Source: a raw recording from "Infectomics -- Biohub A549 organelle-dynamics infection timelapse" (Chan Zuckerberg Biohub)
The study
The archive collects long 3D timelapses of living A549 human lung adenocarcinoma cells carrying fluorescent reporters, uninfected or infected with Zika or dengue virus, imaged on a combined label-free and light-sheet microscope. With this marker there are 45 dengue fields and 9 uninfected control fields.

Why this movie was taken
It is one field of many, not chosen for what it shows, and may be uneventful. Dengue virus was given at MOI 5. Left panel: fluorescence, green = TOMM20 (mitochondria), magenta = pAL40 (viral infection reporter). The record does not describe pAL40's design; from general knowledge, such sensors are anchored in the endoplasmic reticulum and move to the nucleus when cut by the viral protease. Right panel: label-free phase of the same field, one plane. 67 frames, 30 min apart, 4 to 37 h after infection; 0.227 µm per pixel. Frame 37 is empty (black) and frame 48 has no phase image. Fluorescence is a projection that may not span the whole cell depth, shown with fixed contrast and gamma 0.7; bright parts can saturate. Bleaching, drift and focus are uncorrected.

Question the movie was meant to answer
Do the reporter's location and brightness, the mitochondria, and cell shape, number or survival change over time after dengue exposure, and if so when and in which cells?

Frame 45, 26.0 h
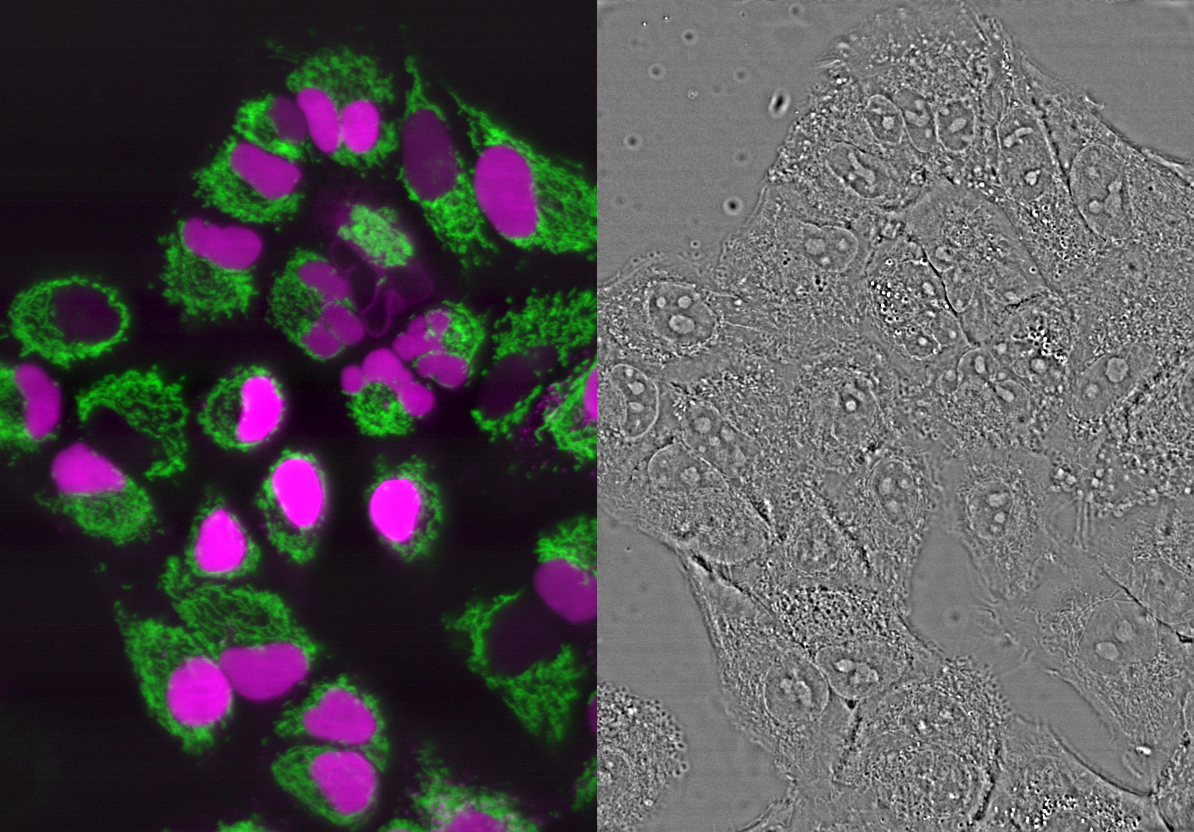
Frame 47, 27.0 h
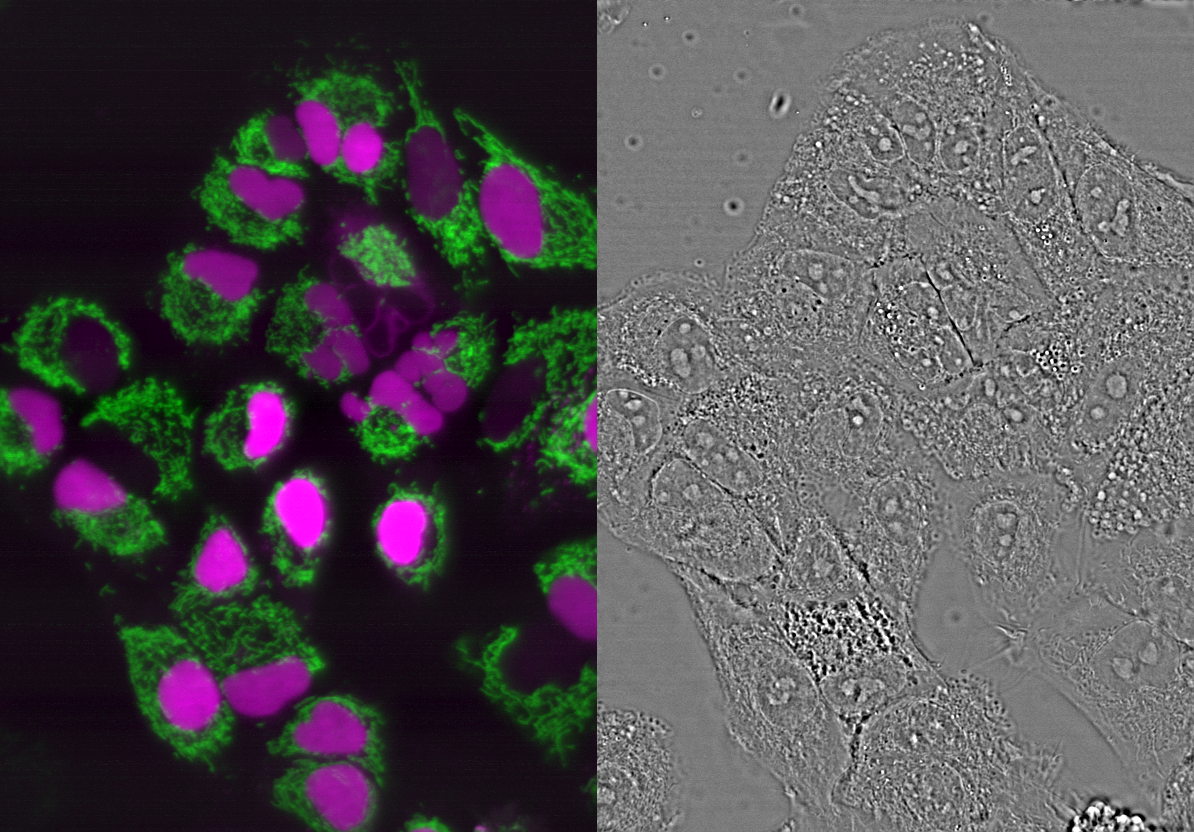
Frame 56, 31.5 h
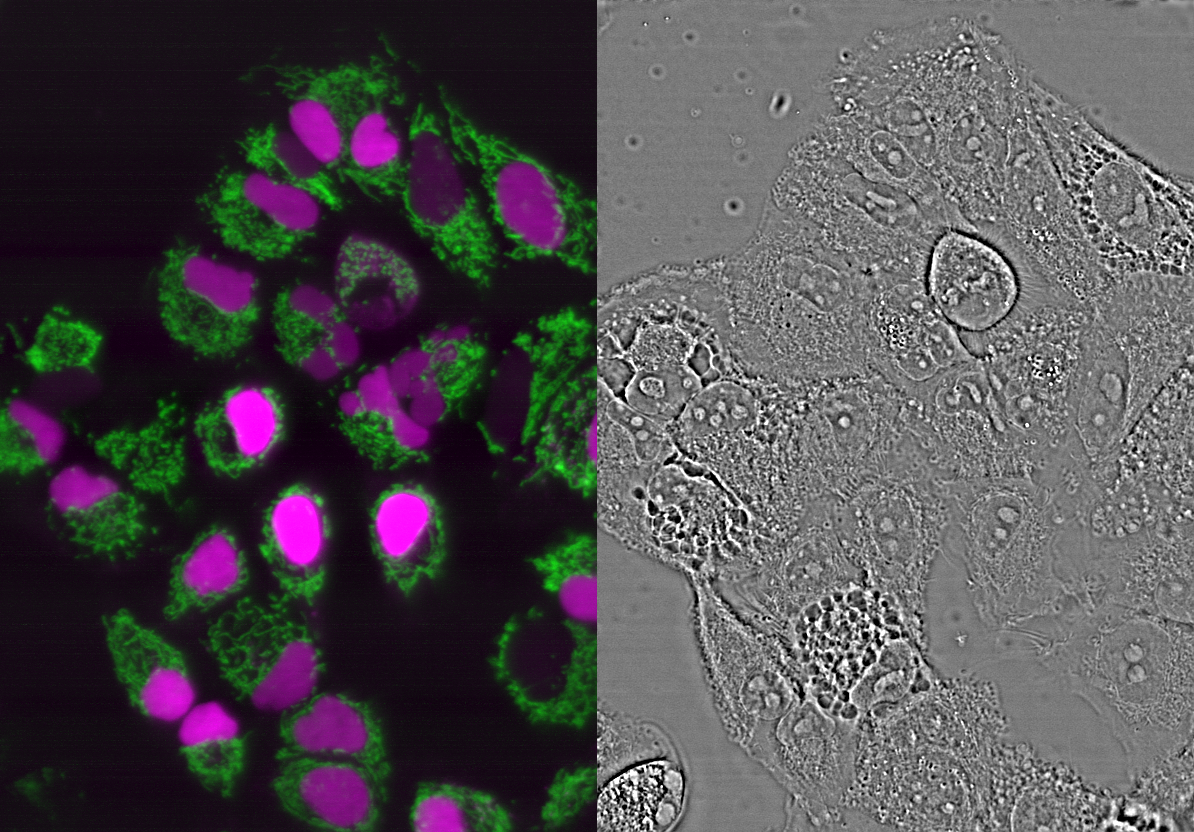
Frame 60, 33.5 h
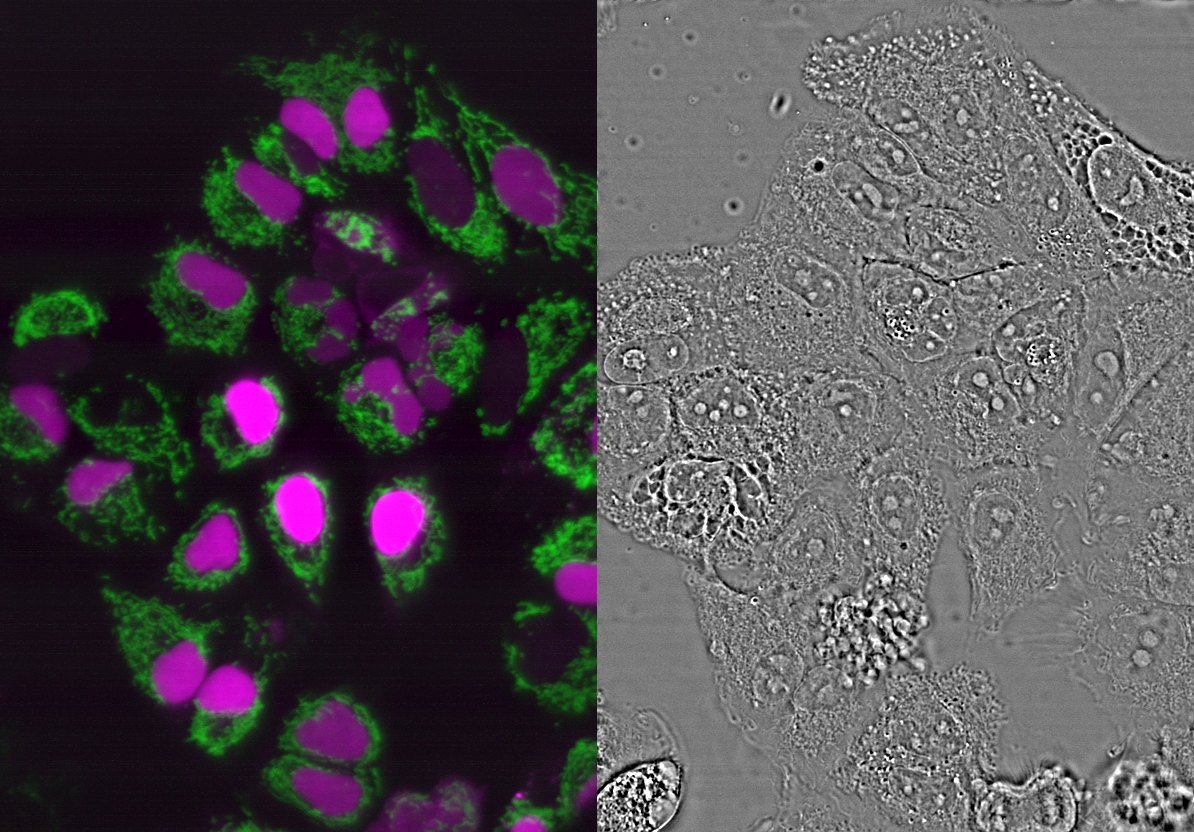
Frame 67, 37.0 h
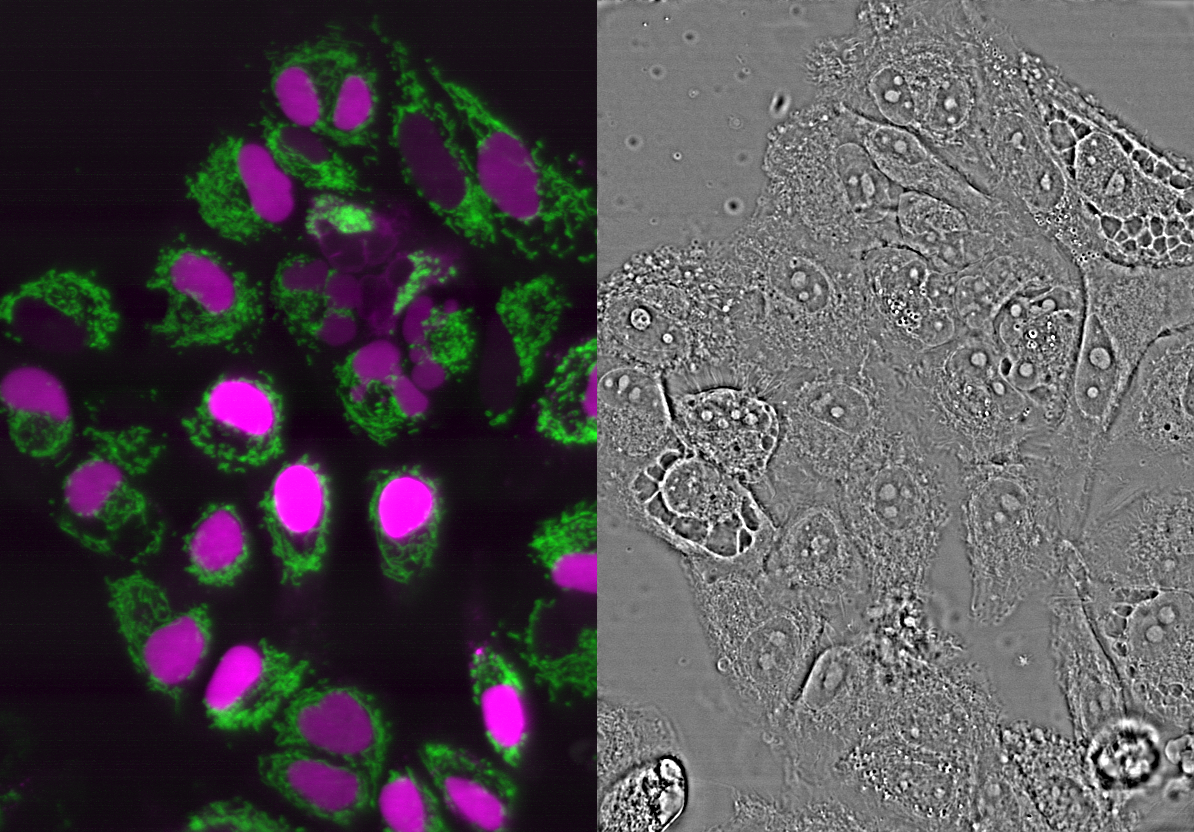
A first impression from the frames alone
Vacuolation is uncoupled from reporter strength, and the brightest cells are spared. Frames: coarse vacuoles fill weak and moderate expressers from about 26-28 h, while the brightest central daughters stay unvacuolated to 37 h. Knowledge: flaviviruses can cause ER-derived vacuoles. Inference: swelling may follow replication stage, an innate or bystander response, or endolysosomal failure. Alternatively, pAL40 brightness may mainly report sensor expression, so weak cells could be the heavily infected ones. Abundant sensor could also compete for the protease and soften damage, which is a guess.

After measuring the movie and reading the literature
Vacuoles after dengue exposure: no brightness link found
From about a day after dengue exposure, some lung cells fill with large bubbles, and in four fields we found no sign that the brightness of a cell's infection reporter predicts which cells do so; in a few cells the bubbles later seem to fade.

What cannot be tested comes first: there is no stain for infection, no marker for the vacuoles, and phase is a single plane. The cause, and whether vacuoles truly vanish, therefore stay open.

Between 26 and 37 h after dengue exposure, 7 of 21 hand-scored A549 cells in this field fill with coarse, phase-dark vacuoles. Mitochondria, recorded separately, open into a mesh around them, so projection, averaging or focus is an unlikely source of their formation. Similar cells occur in 3 of 3 other dengue movies and 0 of 2 uninfected ones. Both controls come from one well, so this is association with exposure. Whole-field coarse texture rises in all four dengue fields, only modestly in A3, and slightly in one control.

The first reader also says the brightest cells are spared. Here 0 of 4 central bright cells vacuolate. They appear to come from two mothers, three are clipped by the display, and four chosen cells would escape by chance with probability 0.17. Widening to the six brightest nuclei, all clean, gives about 0.055, chosen after the fact, which leans towards the reader. Yet three dim cells are clean too, the two groups do not differ in brightness (p=0.19), and 111 nuclei in four dengue fields show no correlation (rho 0.03, p=0.73). A related score found the hand-scored cells with AUC 0.87. 'No link detected' stands; 'the brightest are spared' does not generalise; a modest link remains possible.

Brightness is partly sensor supply: at 4 h the two bright-cell mothers had mean magenta 19 and 32, the two green-only mothers 7 and 5. But four other regions had 17-21 without becoming the brightest, so this is only part of the story. Nuclear over cytoplasmic signal, a better measure in principle, does not separate the groups (31 vs 23, p=0.40), though its two highest values are vacuolated cells. Protection by abundant sensor is unsupported, not disproved.

An unlisted feature is that vacuoles appear to clear in 4 of 12 followed cells, in two fields; one of these seems to die later. Two others collapsed or ruptured, four stayed vacuolated, two began too late. One cleared box did not return to its starting level, and movement out of the plane could imitate clearing.

Flavivirus vacuolation is established: Zika gives ER-derived vacuoles with paraptosis-like death, dengue exposure vacuolates monocytes, and BK polyomavirus gives transient vacuoles. The record has no paper. I rate this a new case of a known kind, worth a follow-up with 3D phase and NS3, ER and LAMP1 stains.

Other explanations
1. Abundant sensor competes for the protease and protects: about 7%. For: 0 of 4 central cells and 0 of the 6 brightest in this field vacuolate. Against: no correlation over 111 nuclei in 4 fields; dim and moderate cells are also clean. Untested directly.

2. Bystander, cytokine or uptake response in weakly infected or uninfected neighbours: about 15% for at least some cells. For: near reporter-negative cells vacuolate (B3 left-top and right-edge, B2 green-only cell by eye), and clearing resembles transient endolysosomal overload. Against: cells with strong nuclear reporter vacuolate too (B3 left-mid, honeycomb, upper-right; a B4 cell). Low sensor does not mean uninfected. Untested.

3. Vacuolation tracks replication stage or viral load: cannot be tested without NS3 or dsRNA; compatible with the best explanation. N/C gives a non-significant lean in its favour (31 vs 23, p=0.40; two highest values are vacuolated cells).

4. Phototoxicity, medium or culture age: about 5%. Against: absent in two uninfected movies of the same length, which share one well.

5. One-plane phase, focus or projection artefact: under 3% for formation, because the separately recorded mitochondria open into a mesh at the same time and place. Perhaps 25-30% for the clearing, because vacuoles may leave the single plane.

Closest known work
Nearest opened: PMC6971992, review describing time-lapse and EM evidence of extensive ER-derived vacuoles and paraptosis-like death in Zika-infected cells. Same: large vacuoles in flavivirus-infected cells, ending in death. Differs: Zika; no reporter-brightness test and no clearing in the passages read. It cites Monel 2017, which I did not read (one wrong or closed id tried; PMC5470047, given in a check, was not tried), and which may describe more.

PMC7508361 (opened): Zika myoblasts, paraptosis-like vacuolation on EM. Differs: fixed endpoints, Zika, muscle.

PMC9640912 (opened): ER-anchored NLS protease reporter in dengue-infected U2OS, nuclear from about 8 h, normalised to ER signal. Same reporter logic as is presumed for pAL40. Differs: no vacuolation in the passages read; 20-24 h.

PMC8121593 (opened): dengue exposure vacuolates blood monocytes through TNF-alpha. Differs: fixed blood cells.

PMC11581322 (opened): BK polyomavirus causes transient endolysosomal vacuolation in a fraction of cells. Closest to the clearing. Differs: unrelated virus, very high dose.

PMC9555206 and PMC5826272: abstracts only.

Left as new, in the searches made: the per-cell absence of a brightness correlation in dengue-exposed A549, and apparent clearing in 4 of 12 followed cells.

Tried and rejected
Whole-field coarse texture is not specific, because control granules and cell edges score too; used for the trend only. Segmented-nucleus ring scores take in neighbours (C4 next to the honeycomb cell) and need a detectable nuclear reporter, so near-negative cells are left out of the 111. N/C ratio was limited by near-background cytoplasm and clipped nuclei. Granular rounded cells at the bottom of control A2_000002, f63-67, are two cells dividing. A4 and two further control movies were not opened (five-movie limit). Lineages were followed by eye. No further test could be added at the final check because the call limit was reached.

